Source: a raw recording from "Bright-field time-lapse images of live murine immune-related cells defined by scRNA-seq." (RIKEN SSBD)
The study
The depositors filmed single live mouse cells in bright field, isolated each with an automated cell picker, and profiled it by single-cell RNA sequencing, which gave its type. One set covers three cell lines (T cell, leukemia, hematopoietic progenitor); the other covers primary CD4+ T, CD8+ T and B cells from blood.

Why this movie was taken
It is one of many recordings linking a cell's appearance to its sequenced type, and was not chosen for any event. The cell was typed as leukemia line; the three lines were apparently imaged as a mixture (inferred from the file name). Nikon Ti2-E, 20x objective, one focal plane, no fluorescent marker: grey levels are optical contrast and depend on focus. 30 frames, 1 min apart, 0 to 29 min. Single panel, 32 x 32 µm, enlarged 4x from 100 x 100 px (0.08 µm per pixel as shown), fixed contrast, no frames dropped or averaged. The crop seems re-centred on the cell in each frame (inferred), so travel cannot be measured. No treatment is recorded; medium, temperature and substrate are unknown.

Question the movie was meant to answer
What do the outline, surface and visible interior of this cell look like over 29 min, and do they change?

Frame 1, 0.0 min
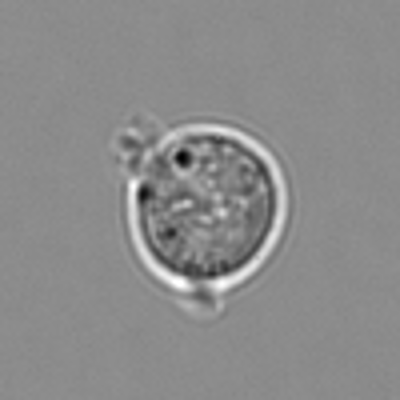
This is a single mouse leukemia-line cell, a blood-lineage cell that grows without the normal limits on division. A cell like this holds its shape through a contractile actin-myosin cortex tied to the plasma membrane, working against internal pressure. Where actin polymerises against the membrane, it can push out ruffles; where the cortex weakens or detaches, pressure can inflate a bleb. The recording asks how stable this surface and the organelles beneath it are over half an hour, in a cell later identified by its RNA.

Now the cell is rounded and about 11 to 12 µm across, with a smooth, continuous edge around most of its circumference, so cortical tension appears to dominate and the cell is not spread. The edge is broken at two places: an irregular, lobed projection a few micrometres long, and a smaller, low cap about 130° farther round the margin. These are probably ruffles or blebs, though attached debris or vesicles cannot be excluded from one frame. The cytoplasm is granular, and three dense round inclusions, up to about 1.5 µm, lie in the half nearer the larger projection; lipid droplets or vacuoles are both possible. No nuclear boundary is clear. The sharp edge and retained contents suggest an intact cell, but do not prove viability.

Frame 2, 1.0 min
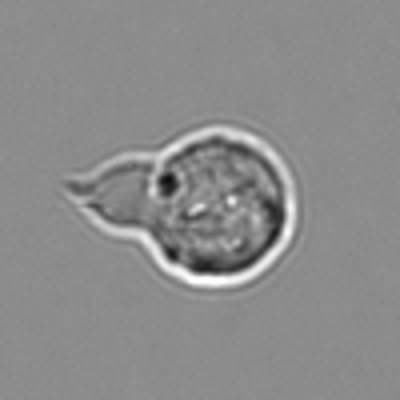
The cell extends its surface projection into one broad, tapering protrusion within a minute, about 7 µm long and 6 µm wide at the neck. The largest inclusion and the projection have both shifted about 35° around the body in the same sense. The cell therefore probably turned slightly in the plane, and this is probably the same projection, enlarged, rather than a new one elsewhere; tilting could still have brought more of it into profile.

The protrusion is smooth and nearly free of granules, while the largest dense inclusion sits at its neck. A meshwork of newly assembled actin commonly excludes organelles in this way, but a fresh bleb can also look clear. The pointed, apparently folded tip favours an actin-driven sheet over purely pressure-driven swelling, which usually gives a rounded dome. The rest of the outline has become slightly angular, and the small cap is no longer visible; it may have been resorbed or turned out of view.

This rapid remodelling favours a living, active surface and makes attached debris less likely for the larger projection. Migration cannot be judged from this crop.

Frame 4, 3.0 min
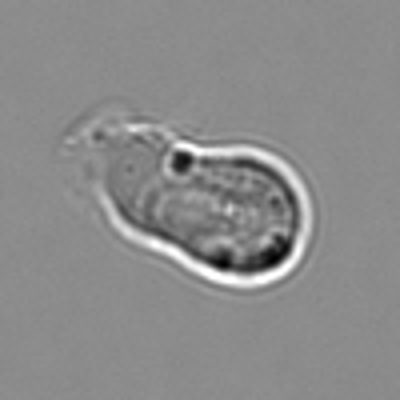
The cell has polarised: it keeps remodelling its protrusion at the same end and now elongates the body toward it. At 2 min the projection broke into folded, ruffling lobes while the body stayed round. Within the next minute it became a broad, clear front ending in a faint, thin veil, and the neck widened from about 6 to 8 µm. This sequence strengthens the case for actin-driven sheets over a simple bleb, although the front's weak outline could also mean that it lies out of focus.

Granular cytoplasm now extends toward the front behind a curved boundary, possibly the nuclear edge. Rear actomyosin contraction probably helps push the contents forward, but the cell may also have tilted. The largest inclusion remains at the neck while other dense material gathers along the rounded rear, so organelles are sorted along the new axis. Such a shape resembles a migrating leukocyte, but without a fixed reference, it does not show that the cell is moving.

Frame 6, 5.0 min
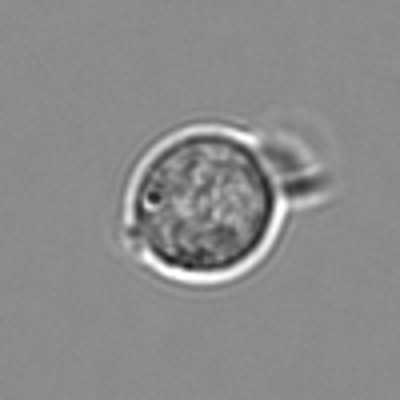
The cell has lost its elongated shape and rounded up again, probably as cortical actomyosin tension pulled the old front back, while thin sheets now project from nearly the opposite side. At 4 min the front had pinched down to a smooth, rounded, granule-free lobe about 6 µm long on a neck roughly 4 µm wide. That shape resembles a bleb, so my earlier preference for actin sheets alone was too strong; the cell may use both. In other cells, a bleb retracts over a minute or two once a contractile cortex rebuilds beneath its membrane (PMC4632591), which fits the lobe's absence at 5 min.

Already at 4 min, before the lobe was gone, a faint, out-of-focus veil stood over the flank, so the cell was probably extending membrane in more than one place at once. At 5 min the new projections, a faint fan and a narrow fin, lie about 150° from the old lobe and look like ruffles seen partly edge-on.

A dense inclusion, probably the one from the neck, still lies near the old front, beside a small surface remnant. It has hardly moved around the body, so the change is a switch in polarity more than an in-plane rotation. The rear dense clusters are less distinct, so the organelle sorting was probably transient.

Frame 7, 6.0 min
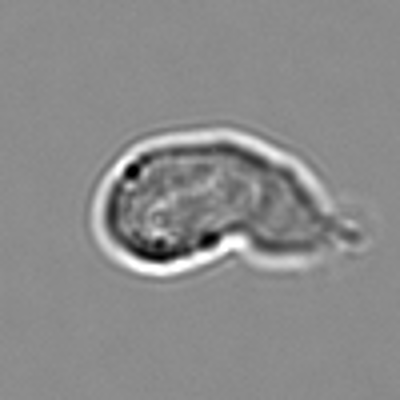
The cell has taken up a new axis. In one minute it goes from round to about 18 µm long, extending toward the side where thin sheets projected at 5 min. The new lobe is about 7 µm wide, nearly granule-free and set off by a curved internal boundary, so actin assembly at this end probably built it, with cortical contraction elsewhere driving cytoplasm in. A narrow, folded process about 3 µm long remains at its tip, probably a ruffle.

A dense inclusion, probably the one at the old front, now sits against the rounded opposite end, where the surface remnant is no longer visible. That supports reversed polarity over simple rotation. Other dense bodies gather along the same end and just behind a one-sided notch, which may mark local cortical contraction or only bending. Organelle sorting is therefore better described as recurring with polarity than as merely transient. Without measurable travel, "front" remains inferred; the narrow process could instead be a tail.

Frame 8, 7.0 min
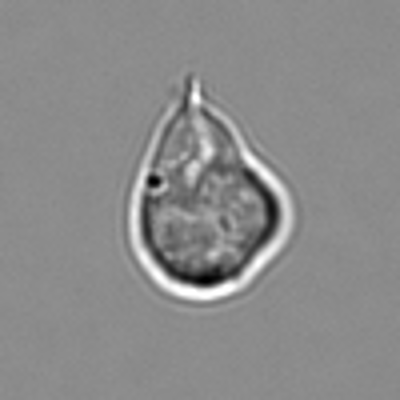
The cell has given up the axis it took at 6 min, shortening into a teardrop about 15 µm long plus a 2 µm spike, with its tapered end about 115° round from the old lobe. The largest inclusion lay almost opposite the process at 6 min but now sits on the flank at the base of the taper, although it has itself shifted by less than 10°. The front has therefore moved relative to the contents, and rigid rotation alone does not explain the change. A broad shoulder where the lobe projected may be its remnant, drawn in by cortical contraction, and the one-sided notch has gone.

The taper has few granules and contains bright, branching streaks leading toward the spike, probably folds in a thin actin-supported sheet, although internal membranes are possible. Dense material still lines the opposite rounded end, which fits a new front here. A contracting tail drawn out to a tip could look similar, so polarity is unstable and its direction uncertain.

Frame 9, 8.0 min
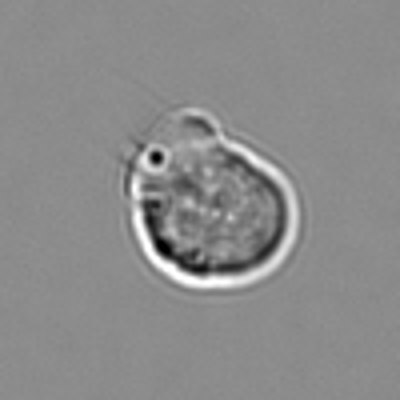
The cell has pulled in its taper and rounded to a body about 11 to 12 µm across, so contractile cortical tension probably won again within a minute. The spike and branching streaks have gone, which fits folds in a flexible sheet better than stable internal membranes, although a focus change could also hide them.

At the same end the cell keeps a low, clear cap about 6 µm wide. One side has a crisp, curved edge meeting the body at a notch, as in a small bleb; the other fades into a thin margin with fine, hair-like extensions, perhaps filopodia, retraction fibres or sheet edges. Continued membrane activity here weakly favours a former front over a tail.

The largest inclusion remains beside the cap, now with a complete bright ring; a refractile lipid droplet is plausible, but a vacuole is not excluded. Dense material now extends along the flank below it instead of concentrating opposite the cap, so organelle sorting has loosened along with polarity, unless the cell rolled.

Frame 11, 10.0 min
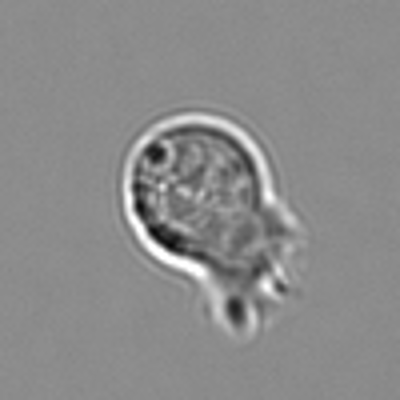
The cell finishes pulling in its cap, passes through an almost smooth, round state, and then builds a new protrusion on the other side. By 9 min the cap and hair-like extensions are gone, so cortical tension has probably closed the outline at about 11 to 12 µm, the size of the rounded body at 0 min. Within the next minute a ragged set of folded lobes breaks out over some 8 µm of the edge, stretching the cell to about 18 µm.

The largest inclusion and the dense flank material keep nearly the same places throughout, which makes this a real reversal of polarity rather than a rolled cell. The inclusion again ends up opposite the protrusion, as at 6 min, but because it hardly moved, the front has relocated around it; it was not sorted to the rear.

Several separate, sharp-edged lobes favour actin-driven ruffling over one pressure-driven bleb. The dark core of the longest lobe is probably a fold seen edge-on, since no such body lay nearby at 9 min, though an organelle remains possible.

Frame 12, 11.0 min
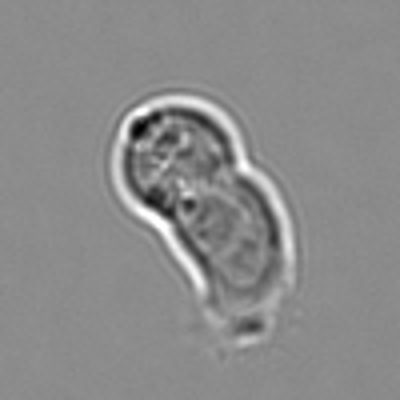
The cell has turned its ragged front into a whole-body extension, reaching about 20 to 21 µm along the axis set at 10 min, so this polarity has lasted past its first ruffles. The separate lobes are now a broad, smooth-sided forward half, about 8 µm wide, ending in a thin clear cap. A waist about 7.5 µm wide separates it from the rounded rear, which has narrowed to roughly 9 µm. Cortical actomyosin tension probably squeezes the rear and drives its contents forward.

A finely textured oval with a curved outline fills the forward half and is probably the nucleus, while coarse granules and most dense bodies stay behind or at the waist. In migrating leukemic T cells, the microtubule-organising centre likewise lies behind the nucleus, in the rear (PMC2808253), although nothing in this movie marks that centre. The waist could resemble a cleavage furrow, but one probable nucleus and a granular rear favour polarised shape change over division.

The dark core at the tip has become a short transverse bar, which favours a membrane fold over an organelle. Travel remains unmeasured.

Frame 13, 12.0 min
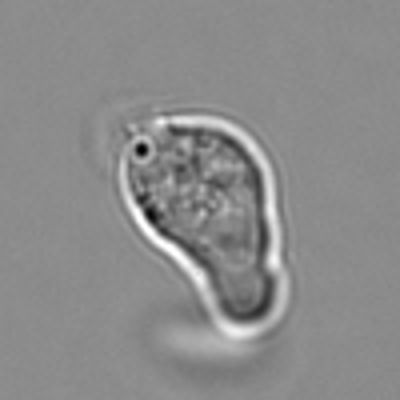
The cell keeps the axis set at 10 min but eases its constriction, so the waist opens into a pear shape about 18 to 19 µm long, with a body about 11 µm wide. A cleavage furrow would normally deepen, so this strengthens the case that the waist was a passing contraction.

The front's thin cap has become a smooth, rounded, granule-free lobe about 6 µm wide, set off by a one-sided notch. Pressure-driven bulging could explain it, as at 4 min, but a blurred band beyond the tip is probably an out-of-focus sheet, so actin ruffling may continue there. The finely textured region still ends in a curved edge behind the lobe, although its rear limit is lost and the nuclear identification remains tentative.

The largest inclusion sits sharply ringed at the far rear, where the outline is broken by tiny fragments and a faint outer veil. Thin membrane is probably being pushed out there or left as retraction remnants; a new front cannot yet be claimed.

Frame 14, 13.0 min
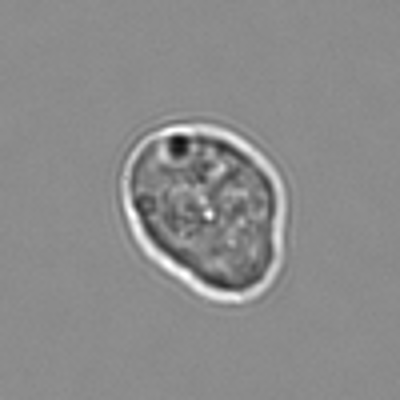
The cell is withdrawing the front it had held since 10 min, shortening within a minute from about 18-19 µm to a blunt pear about 14 to 15 µm long and 11 µm wide. The clear lobe has been absorbed into the body, leaving shallow dents on both flanks, and granules now reach almost to its end. Cortical actomyosin probably rebuilt around the lobe and drew it back while cytoplasm refilled it, as after a bleb. The blurred band beyond the tip has also gone, so any sheet there was probably retracted.

At the old rear, the fragments and veil have given way to a continuous, smooth edge, which favours short-lived membrane projections over lasting debris. A granule-poor crescent lies beneath this edge, perhaps a shallow bleb or the start of a new front, but it barely projects.

The largest inclusion sits about 3 µm farther along the margin and looks broader, while the flank material now resembles a small ring. Slight rolling or a focus shift could explain both, so no organelle growth is implied.

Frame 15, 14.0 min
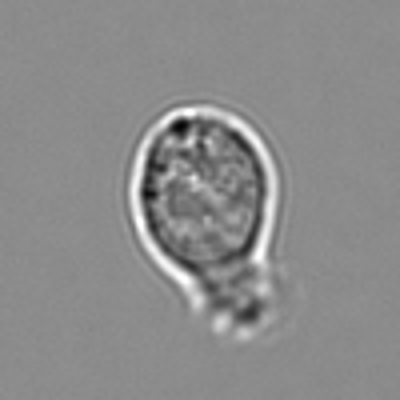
The cell puts out a new protrusion at the end it was withdrawing, so the polarity set at 10 min survived the retraction. Within a minute the blunt pear becomes a smooth oval body, about 10 µm wide, bearing a ragged projection about 6 µm long and 6 µm wide. Its folded, blurred lobes and dark tip patch resemble the ruffles at 10 min, so renewed actin assembly is the likeliest driver; the patch is probably another fold, though an organelle is possible.

A curved dark edge now closes off the granular body at the neck. It could be the nuclear margin, an old cortex left beneath newly advanced membrane, or simply the step from thick body to thin sheet.

The largest inclusion stays opposite the protrusion, which argues against large rotation. The clear crescent there has gone without projecting, so my suggestion of a new front was wrong. The flank ring now appears as compact dark spots, probably through focus or slight rolling.

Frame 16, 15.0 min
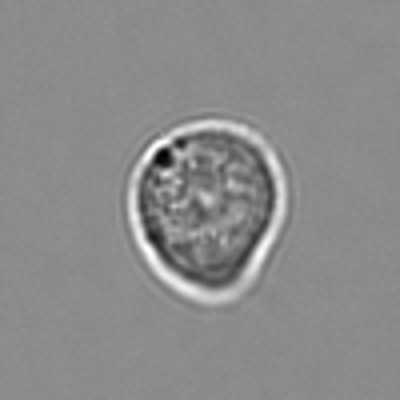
The cell has pulled its renewed front back in, shortening from about 18-19 to 13-14 µm within a minute, so the protrusion at this end was again short-lived. The ragged lobes have given way to a smooth, blunt taper, and the edge is continuous all round. Cortical actomyosin tension probably drew the thin membrane in as its actin disassembled. The dark tip patch left no comparable body in the taper, which favours a fold over an organelle. The curved edge across the neck was probably just the step from thick body to thin sheet, because it went with the projection; a faint arc about 1 µm inside the tip could be its remnant or an optical ring.

The taper keeps some asymmetry here, as at 13 min, so the cell may be cycling between ruffling and retraction at a retained front. The largest inclusion and flank material have probably shifted about 20° together around the margin, suggesting slight rolling or cytoplasmic flow, though exact identities are uncertain.

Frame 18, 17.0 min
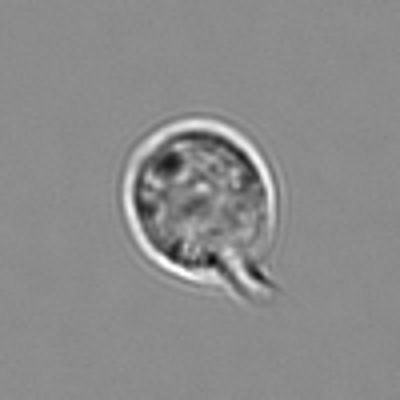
The cell finishes retracting its tapered front and then pushes out a new one on the same side, another round of its ruffle-and-retract cycle. By 16 min cortical tension has closed it into a nearly smooth sphere about 11 to 12 µm across. Within the next minute a narrow projection about 4 µm long breaks out roughly 25° from the old taper, while the body stays round.

Paired streaks running along the projection, and a faint hair-like extension at its tip, fit an actin-supported sheet folded and seen partly edge-on, better than a rounded bleb. Dark spots at its base may be membrane folds or organelles.

"Retained front" at 15 min was too strong, because the taper vanished completely. The repeated return to this side instead suggests a bias that can outlast the visible shape, perhaps in signalling or internal organisation. The largest inclusion remains nearly opposite, arguing against large rotation; its blurred, more inward appearance could reflect focus or a small displacement.

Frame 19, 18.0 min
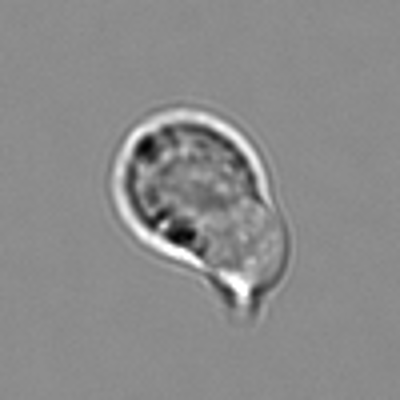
The cell broadens its narrow ruffle into a full front, so this round has gone beyond a surface projection and now deforms the body. Within a minute a smooth lobe about 7 µm wide swells out beside the earlier projection, stretching the cell to about 17 µm, while a folded process a few micrometres long persists at its tip. The rounded outline and the notch at one shoulder suggest that pressure is pushing cytoplasm through a locally weakened cortex, while actin probably still supports the process; the two modes seem to work side by side, as at 6 min. The lobe's weaker edge suggests that it is thinner or lies at another height.

Fine-textured cytoplasm runs into the lobe without a clear boundary, but dense bodies stay behind. Those at the projection's base now form a larger cluster on the flank inside the body, favouring organelles over the membrane folds I also considered at 17 min, though clustering may partly reflect focus. The largest inclusion is again sharp at the rear margin, so the bias toward this side persists.

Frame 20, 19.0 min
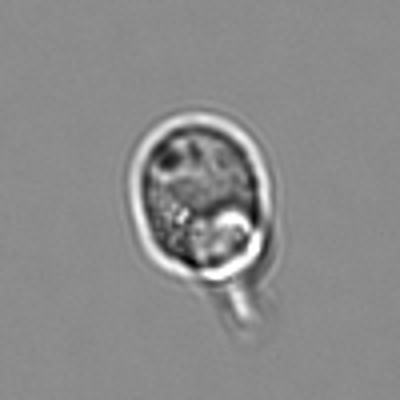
The cell has taken back its broad lobe within a minute, so this front was as short-lived as the earlier ones. The body shortens to a closed oval about 12 by 10 µm, probably because actomyosin rebuilt under the lobe membrane and drew it in, as after a bleb. A straight process about 4 µm long persists at the same end, flanked by faint margins, so a folded, actin-supported sheet or a retraction remnant probably outlasts the lobe.

A sharply curved boundary now encloses a patch about 4 to 5 µm across just inside the former front, bulging toward the cell centre. Its granular texture suggests part of the lobe folded over or under the body; a large vacuole, perhaps fluid trapped by closing ruffles, is possible but unproven.

The compact flank cluster of 18 min has given way to fine granules, so it was probably a loose or focus-dependent grouping. The largest inclusion, still opposite the process, sits slightly deeper.

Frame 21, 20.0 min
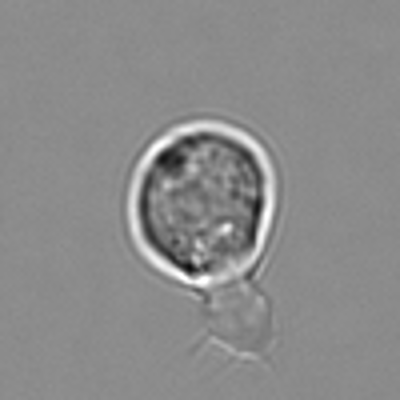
The cell opens a thin, flat sheet at the end where the straight process stood, while the body stays closed and rounds slightly to about 12 by 11 µm. The sheet, roughly 5 to 6 µm long and 5 µm wide, has almost no granules and barely differs in contrast from the medium, so little cytoplasm has entered it. That fits actin-driven extension better than the pressure-driven swelling suggested at 18 min. A sharp, angular line crosses its far margin, probably an upturned ruffle, and faint hair-like lines reach beyond it. The process was therefore probably a similar sheet folded or seen edge-on, rather than a retraction remnant.

The curved boundary inside the body has gone, leaving a small bright streak and ordinary granular cytoplasm. This favours a transient fold of the lobe over a lasting vacuole, though a vacuole that emptied within the minute remains possible. The largest inclusion is back against the opposite margin, so the bias toward this side persists.

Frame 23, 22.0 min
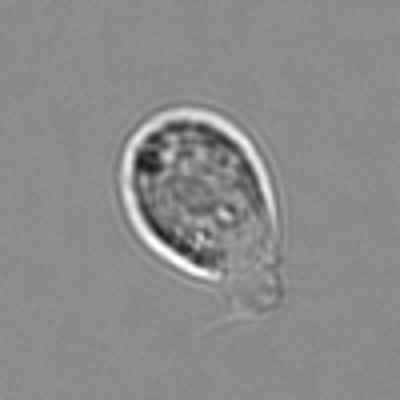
The cell folds its flat sheet and reopens it within two minutes, this time drawing the body into the front. At 21 min the sheet has become a streaked, high-contrast process about 4 to 5 µm long. By 22 min a thin, ruffled sheet is back at the same end, with a faint linear extension at its margin. This supports the view that such processes are folded sheets, although retraction and rebuilding between frames would look similar.

The body now stretches into an egg shape about 11 µm wide. Its sharp edge has disappeared at the front, so cytoplasm probably thins gradually into the sheet instead of ending at a step. Coarse granules stay out of this zone, as an actin meshwork would require.

The bright streak of 20 min now resembles a ringed body about 1.5 µm across. A vesicle is plausible, perhaps fluid taken in by ruffling, so I dismissed a lasting vacuole too readily; a focus change or lipid droplet remains possible. The largest inclusion stays at the rear, so polarity holds.

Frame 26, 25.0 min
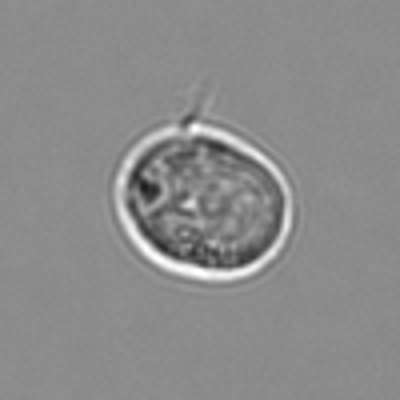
The cell runs through another front and withdraws it, while thin processes appear away from that front. At 23 min it widens the sheet into a ragged, body-wide front with a folded rim and spikes up to about 4 µm long, probably actin-bundle filopodia or edge-on folds. By 24 min a smooth lobe about 9 µm wide replaces them behind a one-sided notch, and by 25 min the cell has closed to an oval about 13 by 11 µm. Ruffling thus gives way to a rounded lobe that cortical contraction probably draws in, as at 12 to 13 min.

A forked, hair-like process stood close to the largest inclusion at 24 min, before the lobe was withdrawn. At 25 min a similar one sits on the flank, about 70° from the inclusion. The inclusion turned about 30° one way around the body while the process shifted about 30° the other way, so either membrane slid over the contents or the second process is new. It could be a ruffle or a retraction fibre; reversal is unproven, but the bias toward one side is no longer exclusive.

A bright body remains inside, though its changing shape and position leave its identity with the 22 min vesicle uncertain.

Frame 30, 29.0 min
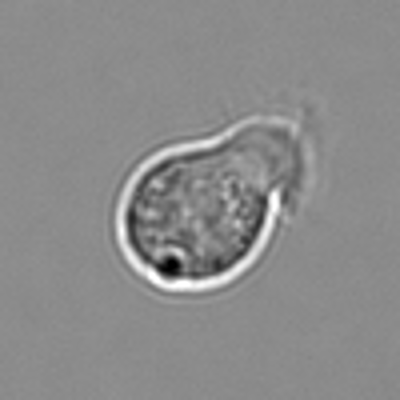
The cell returns to its favoured side and builds two more fronts there, so the process on the flank at 25 min did not start a reversal. By 26 min that process has gone, and a thin fan about 5 µm long, edged by spikes or folds, opens opposite the largest inclusion. Its lack of granules fits an actin-supported sheet. By 27 min the cell has withdrawn it to a small point, probably through actin disassembly and cortical contraction. It then stretches into an egg with ragged tip lobes, and by 29 min has a clear lobe about 6 µm wide with a blurred sheet beyond, so pressure and actin may again act together.

From 25 to 28 min the front, the inclusion and probably the interior turn some 35 to 40° in the same sense, suggesting that the cell rotated while keeping its polarity. In the last minute the inclusion alone slides about 3.5 µm farther along the margin, while the interior barely turns and the front advances only some 10 to 20°. The inclusion is therefore not rigidly fixed to the cell's axis.

Over 29 min, outline and surface changed repeatedly while a smooth, contractile body kept re-forming. Recurrent remodelling supports a living cell, but neither travel nor a stable nuclear boundary was resolved.

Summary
This leukemia-line cell repeatedly pushes its membrane outward and pulls it back. Actin assembly probably builds the thin, folded sheets, internal pressure probably inflates the smooth, granule-poor lobes, and cortical actomyosin probably restores the rounded body. No molecule was labelled, so these drivers are inferred from shape.

The cell began rounded with a lobed projection (0 min), which enlarged into a front by 1-3 min and was withdrawn by 5 min. A faint veil over the flank at 4 min shows that sites of extension overlapped in time. The cell extended on nearly the opposite side at 6 min, became a teardrop at 7 min and was almost smooth and round by 9 min. At 10 min it broke out on another side and stretched to about 20 µm at 11 min. It then cycled through withdrawal (13, 15-16, 19, 25, 27 min) and renewed fronts (14, 17-18, 20-24, 26, 28-29 min), mostly on one side of the body. Thin processes away from the front (24-25 min) did not start a reversal. By 29 min the cell again had a clear lobe with a blurred sheet beyond it.

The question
The movie answers clearly for the outline and surface, and partly for the interior. The outline alternates between a smooth, rounded body 11 to 12 µm across (9, 16 min), tapered or pear shapes (7, 13 min) and a lobed front (18, 29 min), often changing within one minute. The surface changes from a continuous edge to ruffles, thin processes and sheets. A T-line cell filmed in the same way stayed nearly round, so these shapes are not a product of the imaging. The cytoplasm is granular but sparse in most fronts. A dense inclusion, probably the same one throughout, stays near the margin, while other dense bodies gather and disperse or change focus. One unlabelled focal plane resolves neither a stable nuclear boundary nor organelle identity, and re-centring hides travel.

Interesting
1. From 10 min, every main front lies about 150 to 180° from the largest inclusion, even after complete rounding (16 min). The front, the inclusion and probably the interior then turn together by several tens of degrees (23-28 min), which favours a cue inside the cell over a fixed outside one. The cell may keep a polarity memory. The inclusion itself is unlikely to set it: the first front formed beside it, and it slid along the margin alone in the last minute, so it may only be a passenger at the rear. Two other leukemia-line cells from the same set show a knob with dense contents that is mostly opposite their ruffles. In neutrophil-like cells, directional memory has been tied in part to the membrane-cortex linker moesin at the rear (PMC8595366). Confidence is moderate. Test: image centrosome, moesin and Rac or PI3K reporters, and remove microtubules with and without a ROCK inhibitor, since nocodazole alone raises RhoA activity and blebbing in T cells (PMC2808253).

2. Smooth lobes arise beside or after folded sheets (12, 18, 24, 29 min), suggesting that the cell couples pressure-driven and actin-driven protrusion. Migrating cells in embryos often form both at once (PMC3989058). Confidence is moderate, because focus can mimic thin sheets. Test: image membrane and F-actin in 3D, then inhibit Arp2/3 or myosin II separately.

3. Withdrawal recurs every few minutes without a fixed interval, but full rounding came only at 9 and 16 min, and nearly at 27 min. This may reflect an excitable cortex or weak adhesion that leaves fronts unanchored. Confidence is low: this is one cell sampled each minute. Test: film many cells every few seconds on adhesive and non-adhesive surfaces in a fixed field, and measure travel, cycle timing and calcium or RhoA activity.

